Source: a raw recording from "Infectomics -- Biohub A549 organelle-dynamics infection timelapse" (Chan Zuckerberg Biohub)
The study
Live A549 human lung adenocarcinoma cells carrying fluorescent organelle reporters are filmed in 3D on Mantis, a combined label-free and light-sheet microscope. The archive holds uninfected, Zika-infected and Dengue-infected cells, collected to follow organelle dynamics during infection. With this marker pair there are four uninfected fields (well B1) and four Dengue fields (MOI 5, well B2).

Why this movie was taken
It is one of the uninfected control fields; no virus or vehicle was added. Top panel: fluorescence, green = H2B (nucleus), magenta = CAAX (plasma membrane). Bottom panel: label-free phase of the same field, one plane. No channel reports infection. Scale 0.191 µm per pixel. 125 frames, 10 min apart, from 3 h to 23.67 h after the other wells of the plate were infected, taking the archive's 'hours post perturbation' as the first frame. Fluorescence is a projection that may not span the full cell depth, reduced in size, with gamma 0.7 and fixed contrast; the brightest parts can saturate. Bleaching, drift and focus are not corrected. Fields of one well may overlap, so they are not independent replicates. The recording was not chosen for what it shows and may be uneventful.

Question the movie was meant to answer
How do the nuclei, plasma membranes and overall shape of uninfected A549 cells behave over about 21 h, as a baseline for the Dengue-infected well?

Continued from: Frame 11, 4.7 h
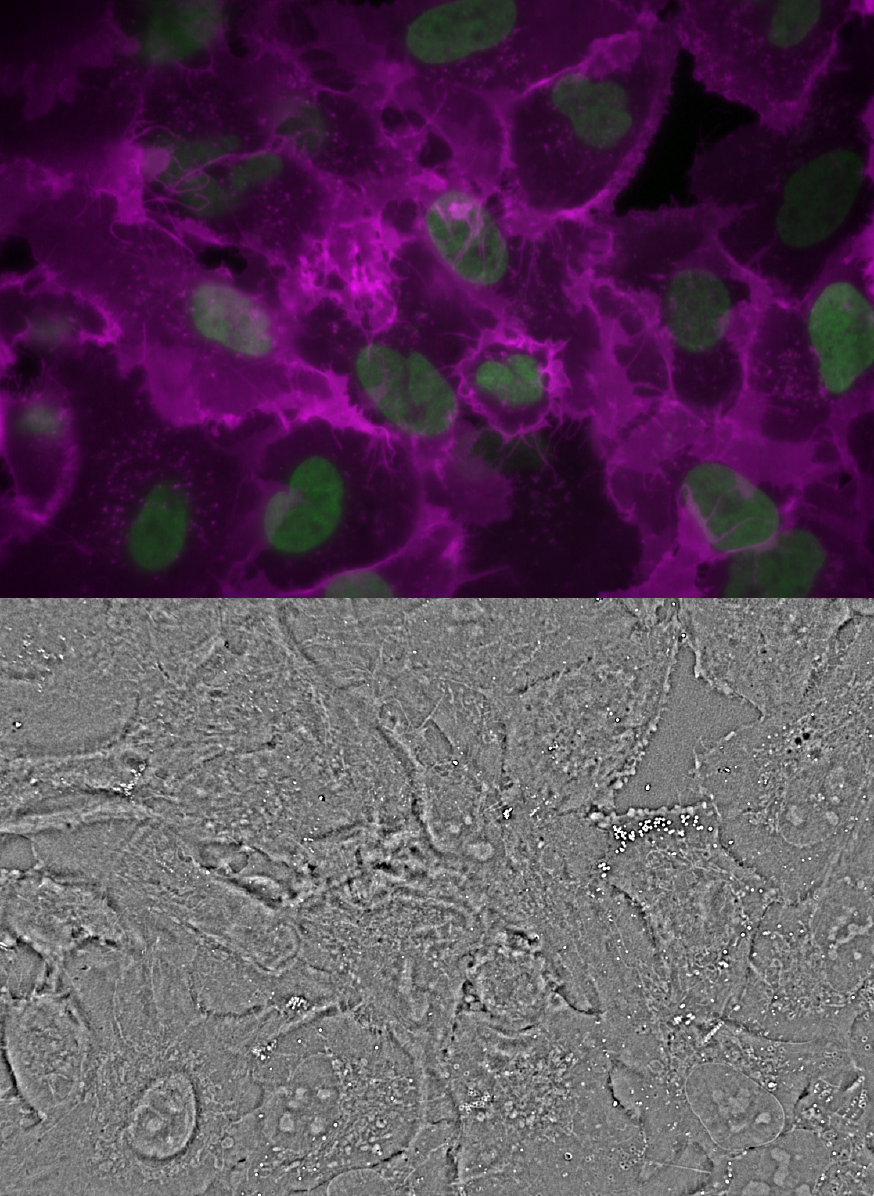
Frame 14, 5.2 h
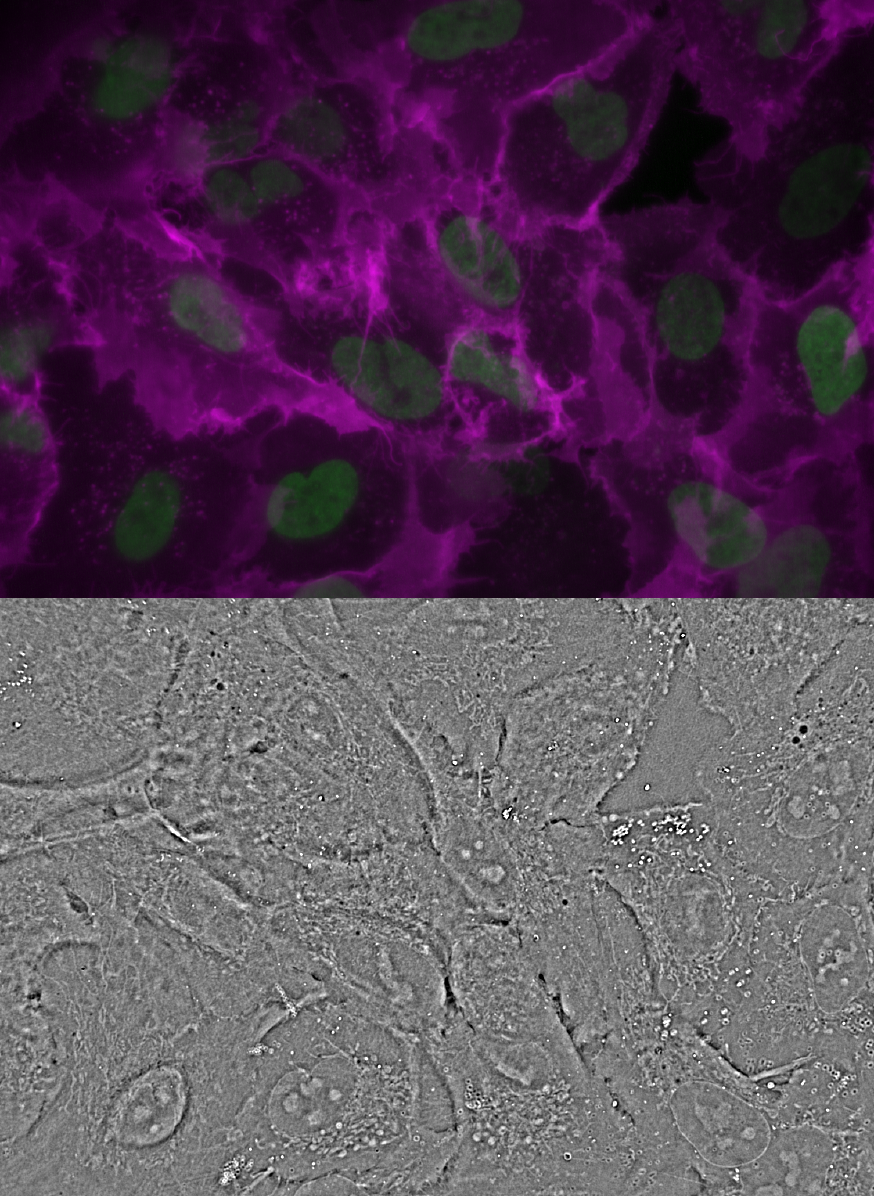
Both divisions are giving way to interphase, as the daughters flatten and rejoin the sheet. In the first pair, the clear daughter's H2B-labelled nucleus lengthens from a compact oval into a curved, less regular shape, while its tight CAAX ring opens into a wider, uneven margin. Phase shows its rough, thick edge giving way to a flat body by 5.0 h. Renewed adhesion and actin-driven spreading probably drive this, stretching the new nucleus as the cell thins.

At the left edge, the second pair's two nuclei become distinct by 4.8 h, supporting successful chromosome segregation. They probably settled back into the imaged depth as the daughters flattened.

The suspected sister of the first daughter still shows no nucleus. Its CAAX-rich folds have partly condensed, with strands stretched over a neighbour, and phase is smoother there, suggesting flattening too. The small hole beside it closed between 4.8 and 5.0 h, as neighbouring membranes covered it. The main open gap is only slightly smaller; a rounded ruffle seen at its edge at 4.8 h did not last.

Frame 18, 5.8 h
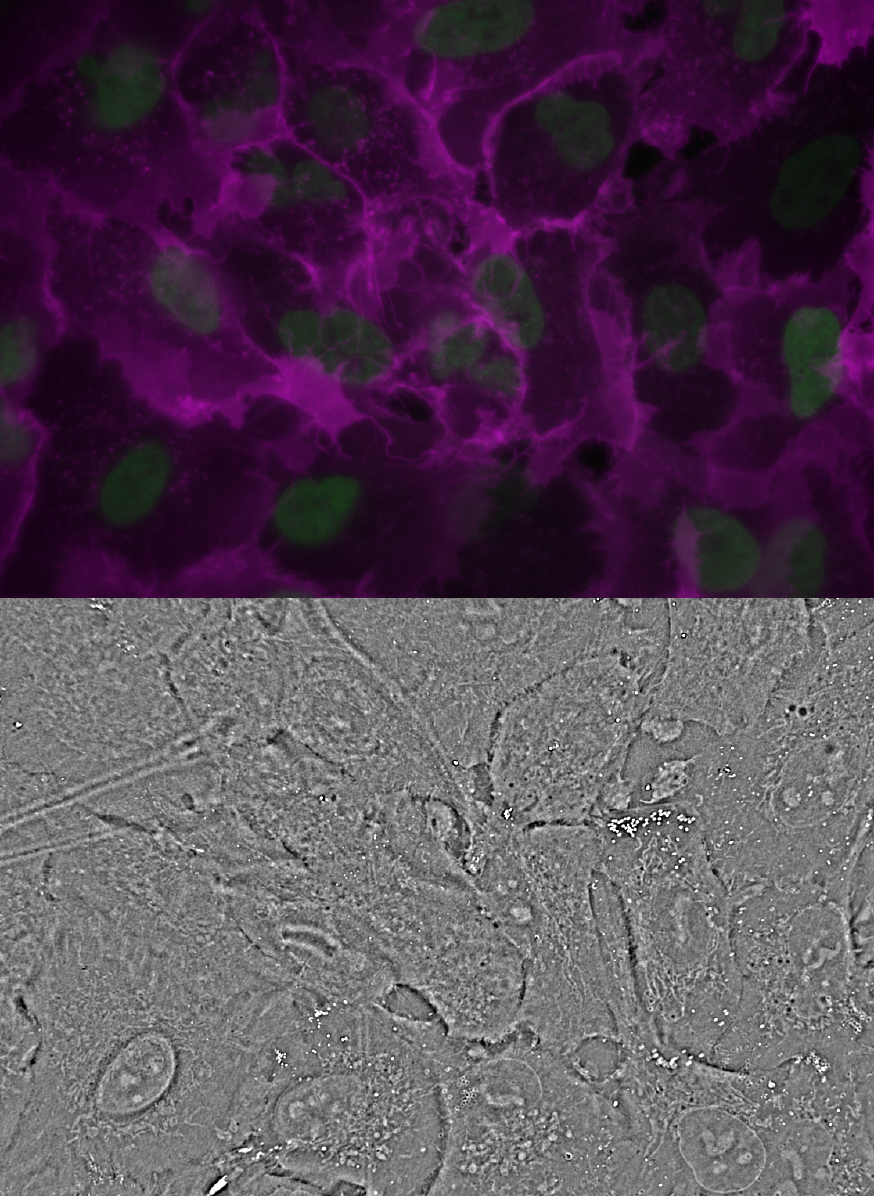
The open gap, stable for much of this interval, is now being covered. Its outline changes little through 5.5 h, starts to shrink at 5.7 h, and by 5.8 h CAAX-labelled membrane spans most of it, leaving a few bare pockets. Phase shows rounded, ruffled lobes inside, so several neighbours probably extended actin-driven lamellipodia at once. Whether this cover lasts is not yet known.

Closure is local, because small holes open elsewhere along the borders of the respreading daughter and its neighbours, probably where shifting cells pull thin margins apart. That daughter's H2B-labelled nucleus has gone from a curved bar to a plainly lobed shape, while its CAAX margin stays irregular. The large neighbouring nucleus still carries the cleft seen since early in the recording. CAAX strands now cross it, but the cleft has hardly changed, so they probably lie over the nucleus rather than indenting it.

The suspected sister's folds first condense into a bright bar, then loosen into fine, curved strands. Without a visible nucleus, its identity remains unproven.

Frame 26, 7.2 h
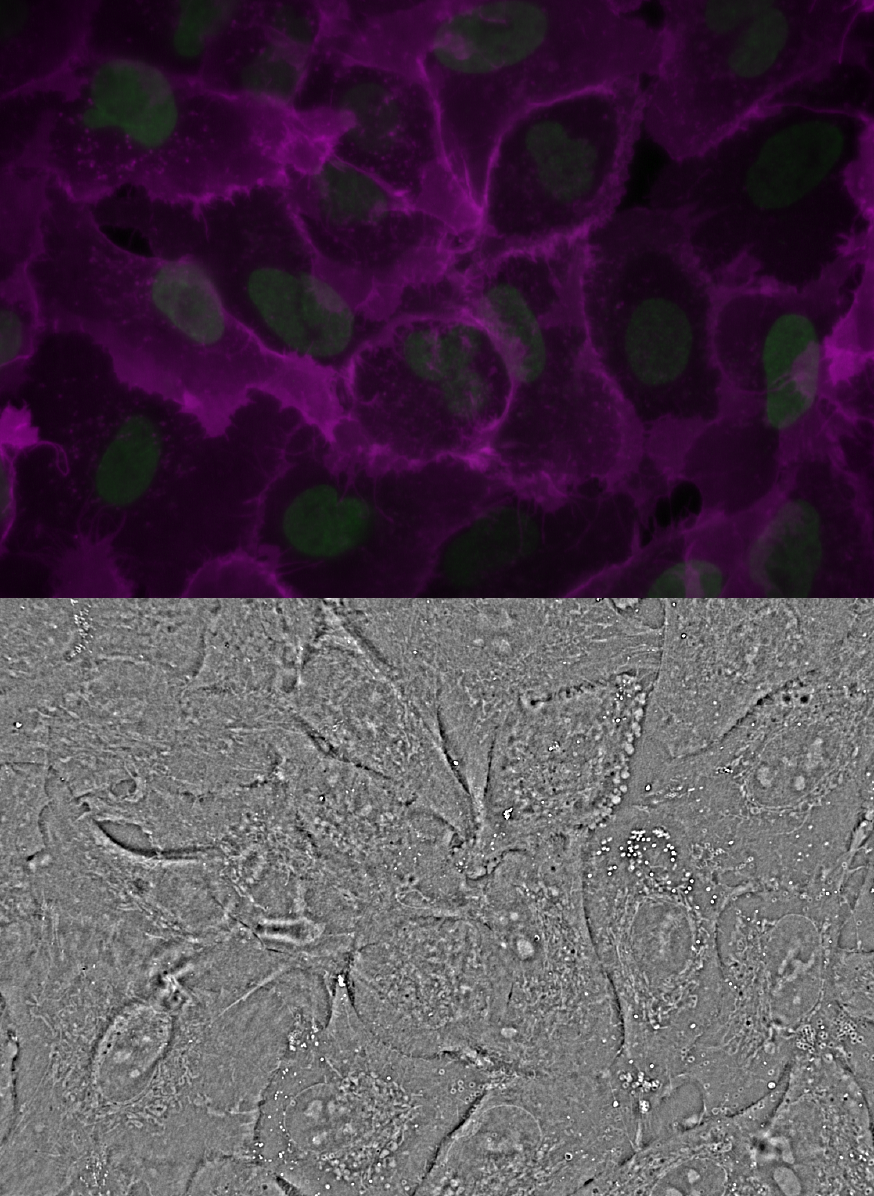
The respreading daughter is settling into the sheet. Its CAAX-labelled folds rearrange into a ragged ring by 6.3 h, then a smoother, nearly continuous border by 6.7 h, probably as stored membrane is used for spreading and new contacts stabilise. Its H2B-labelled nucleus stays deeply lobed, and at 6.3 h looked almost like two bodies in one outline. The suspected sister's strands flatten away without revealing a nucleus. A neighbour with a dim, lobed nucleus, traceable to the start of the recording, moves over that site. Failed cytokinesis, leaving a binucleate or multilobed cell, is now a serious alternative.

The large cleft nucleus keeps its cleft as the crossing strands clear, so those strands did not make it and a stable envelope fold is likelier.

The open gap's cover held only in part: a narrow bare slit persists. Below it, the granule-bearing cell's margin has advanced, and its refractile granules have gone from a band along the edge to a cluster near the nucleus, probably through spreading and motor transport. Farther left, a crescent hole opens by 7.0 h, after the cell above it pushes out a spiky, CAAX-rich front.

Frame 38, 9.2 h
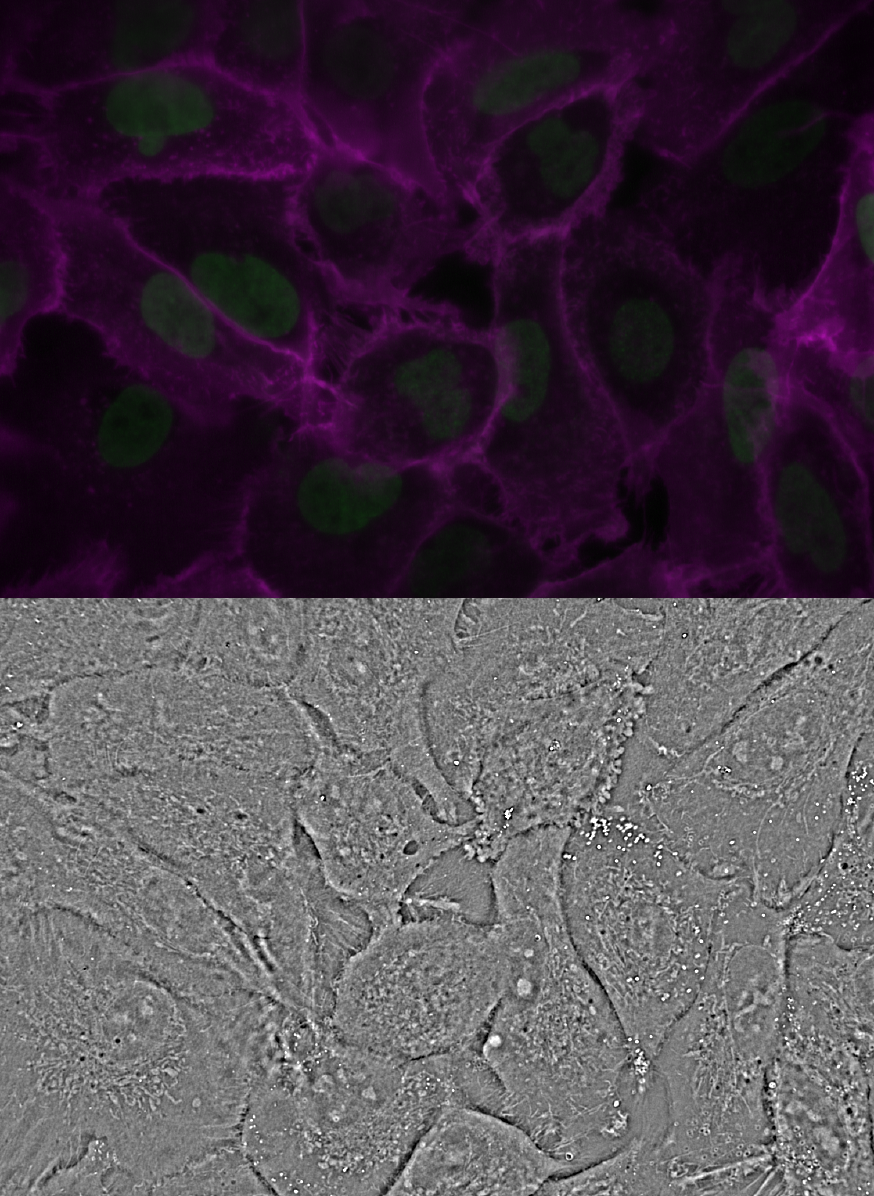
The sheet is rearranging by contraction and overlap loss, with no new mitosis visible. The left crescent hole closes by about 7.8 h, while a gap opens above the respreading daughter from about 8.2 h and widens to 9.2 h. Fine CAAX-labelled strands cross it, probably retraction fibres left as both margins pull back. In phase the daughter takes on a compact, sharply edged outline, so its spreading has paused or partly reversed. Its nucleus stays lobed within one outline, leaving failed cytokinesis possible but unproven.

To its left, the two paired nuclei move together until one narrow CAAX-bright border separates them. The broad lamella below them thins and withdraws, mostly after 8.2 h, probably removing stacked membrane; bleaching may add to the field-wide dimming.

The granule-bearing cell's refractile cluster disperses, with some granules returning to its upper edge, so their earlier gathering near the nucleus was reversible, as motor transport would allow. The slit beside it persists.

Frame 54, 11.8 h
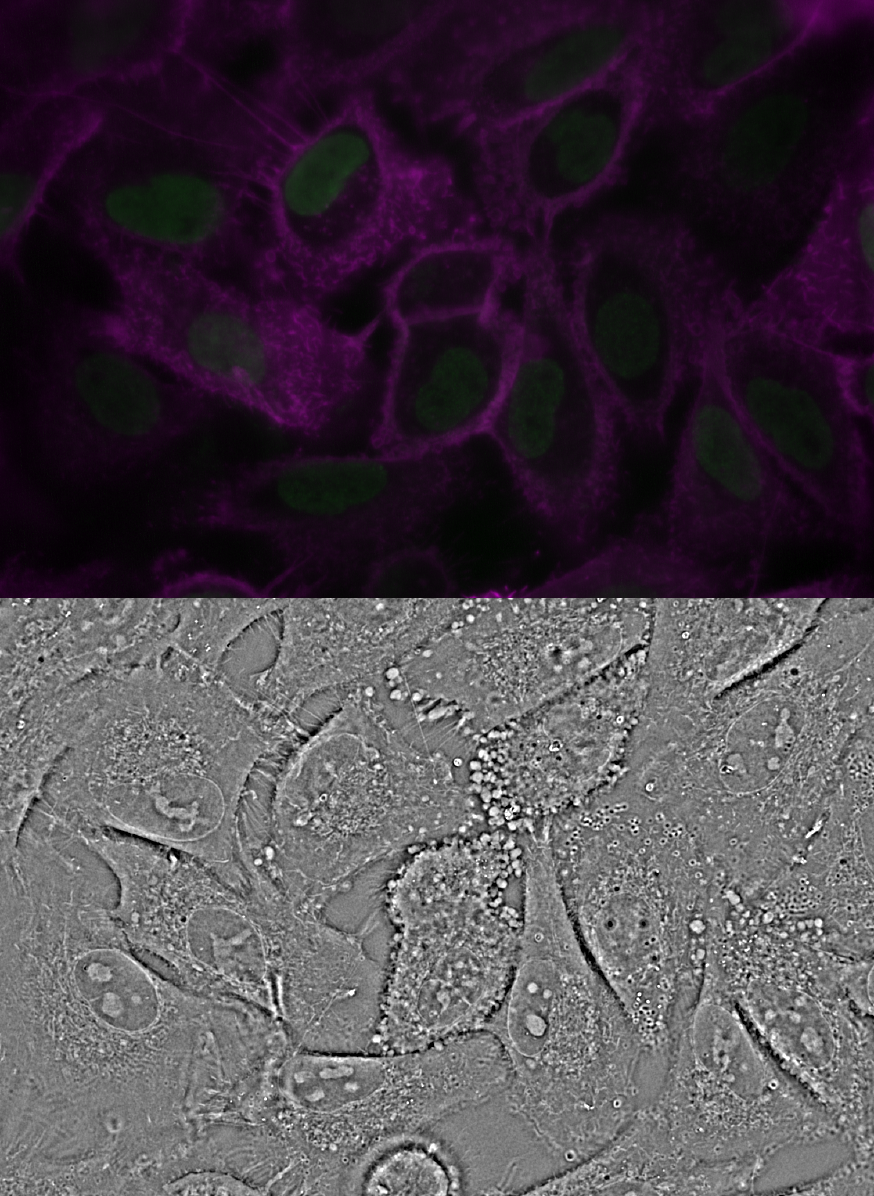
The sheet is breaking into contracting and migrating cells. The cell above the respreading daughter pulls in its spread edges by 9.7 h, and CAAX-labelled strands stretch from it across the widening gaps. By 10.5 h it lies against the daughter, and by 11.0 h a smooth CAAX-rich border joins them. This is a weakly labelled neighbour, because its dim, lobed H2B nucleus can be followed back to the start; that nucleus now shrinks and fades, probably lifting out of the imaged depth as the cell rounds. Actomyosin contraction with local adhesion release probably explains the retraction. Rough, beaded margins in phase suggest blebbing, though focus has shifted. The daughter's nucleus stays grooved.

Neighbours move into the vacated space. A cell from the upper left advances fastest late in the interval, with a broad, punctate CAAX front and long trailing fibres; its irregular nucleus becomes a smoother, elongated oval by 11.8 h, perhaps reshaped by migration. The paired nuclei slide past one another and part, while the dimmer one's cell spreads toward the daughter.

At the bottom edge, a cell draws up into a dome from about 9.5 h and is a thick-edged round body by 11.8 h. Its dim, bilobed nucleus is still uncondensed at 10.5 h, which argues against mitotic entry and favours contraction or detachment; it then fades, probably rising above the imaged depth.

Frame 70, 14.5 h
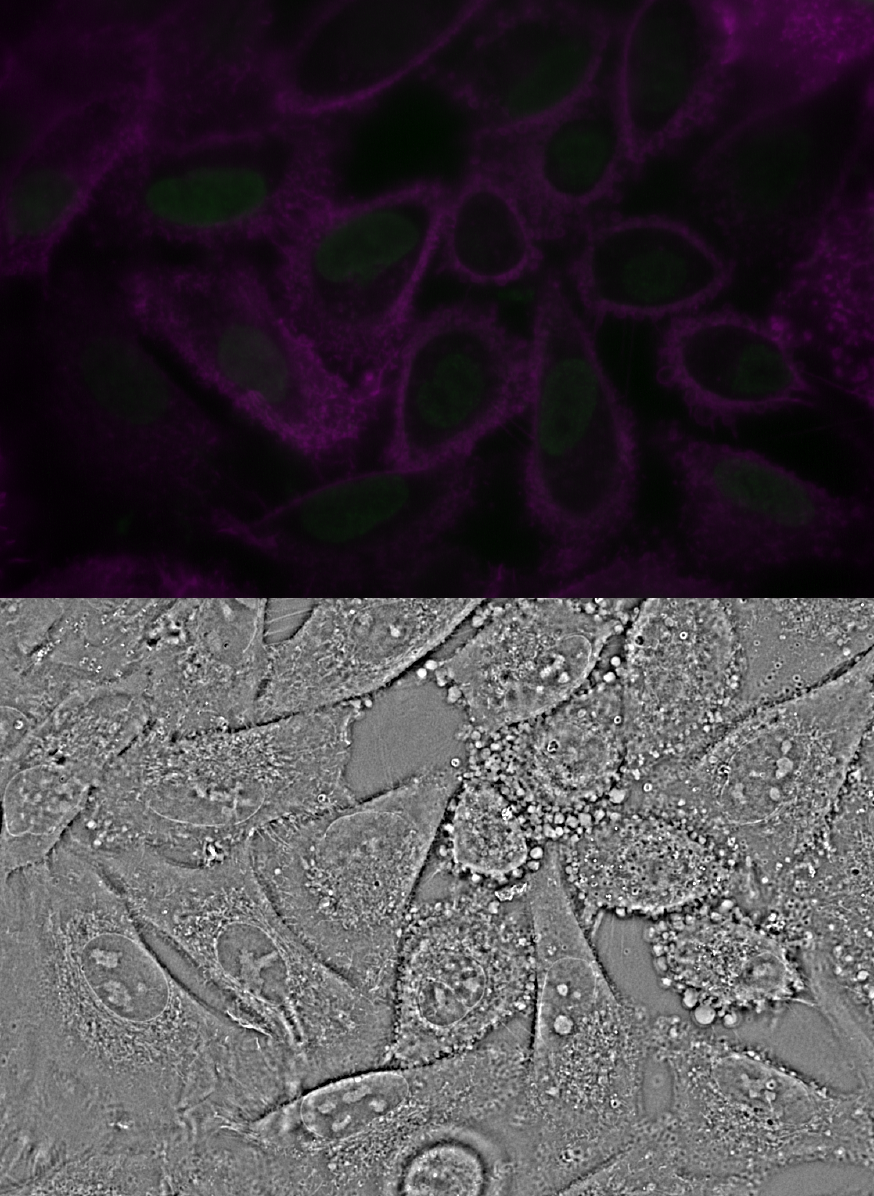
The sheet is splitting into two behaviours: cells on the left keep crawling, while those in the centre and right contract. The migrating upper-left cell fills the bare pocket beside the daughter by about 13 h and settles into a polygon, while a gap opens behind it and widens. Around the daughter, neighbours pull in to ovals with bead-like, probably blebbing margins, the far-right cell last, after 13.2 h. Actomyosin tension outpacing adhesion probably drives this. At 13.8 h alone the imaged layer probably sits nearer the substrate, and CAAX shows broader lamellae under several cells, so the thin rims at other times overstate the loss of spread area. Nuclei show no fragmentation, so apoptosis is not evident; light stress is possible. Similar contraction in Dengue wells could not be attributed to virus alone.

The weakly labelled neighbour bordering the daughter rounds into a separate small body. Only a faint trace of its H2B nucleus remains, probably because bleaching and depth hide it, so it is not evidence for an anucleate sister.

The domed bottom cell has stayed round for about four hours without dividing, making normal mitosis less likely than arrest or detachment.

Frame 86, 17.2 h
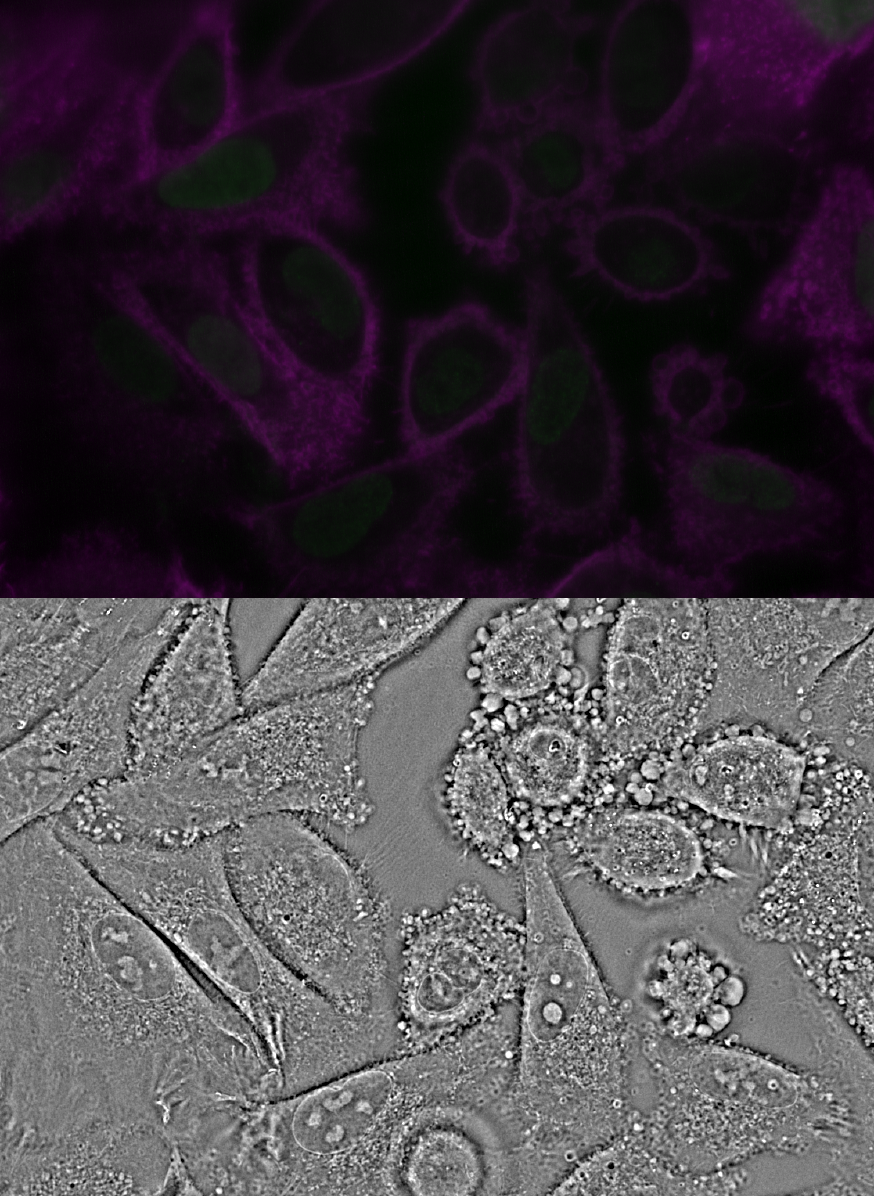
Contraction is spreading outward from the centre, and neighbouring cells are losing their contacts. The migrating cell that had settled as a polygon releases its edge beside the central cluster between 15.3 and 15.8 h and draws into an oval, joining the gaps into a wide bare channel. Its nucleus is disturbed too: a rounded H2B-labelled bud, some 4 µm across, pushes out between 14.5 and 15.0 h and stays on a short neck until 15.3 h; as the cell contracts it stops being distinct, leaving a notched nucleus. In A549 and other cancer cells, forced actomyosin contraction ruptures nuclei (PMC5527285), but here the cause is not reported.

The large cell to the right of the cluster also pulls in from about 15.8 h and gains a blebbing margin. Parallel strands anchor the oval cell below it, probably retraction fibres. Upper-left cells now narrow and bead too, so the earlier left-right split was only temporary.

The isolated lower-right cell goes further, shrinking to a small body covered in large blebs, while its nuclear H2B fades from view by 16.7 h. Death is now plausible, but detachment lifting the nucleus out of depth would look similar, and no chromatin fragments are visible there.

Some cells stay flat with distinct nucleoli, so the response is uneven. The domed cell remains round after more than six hours, again arguing against normal mitosis.

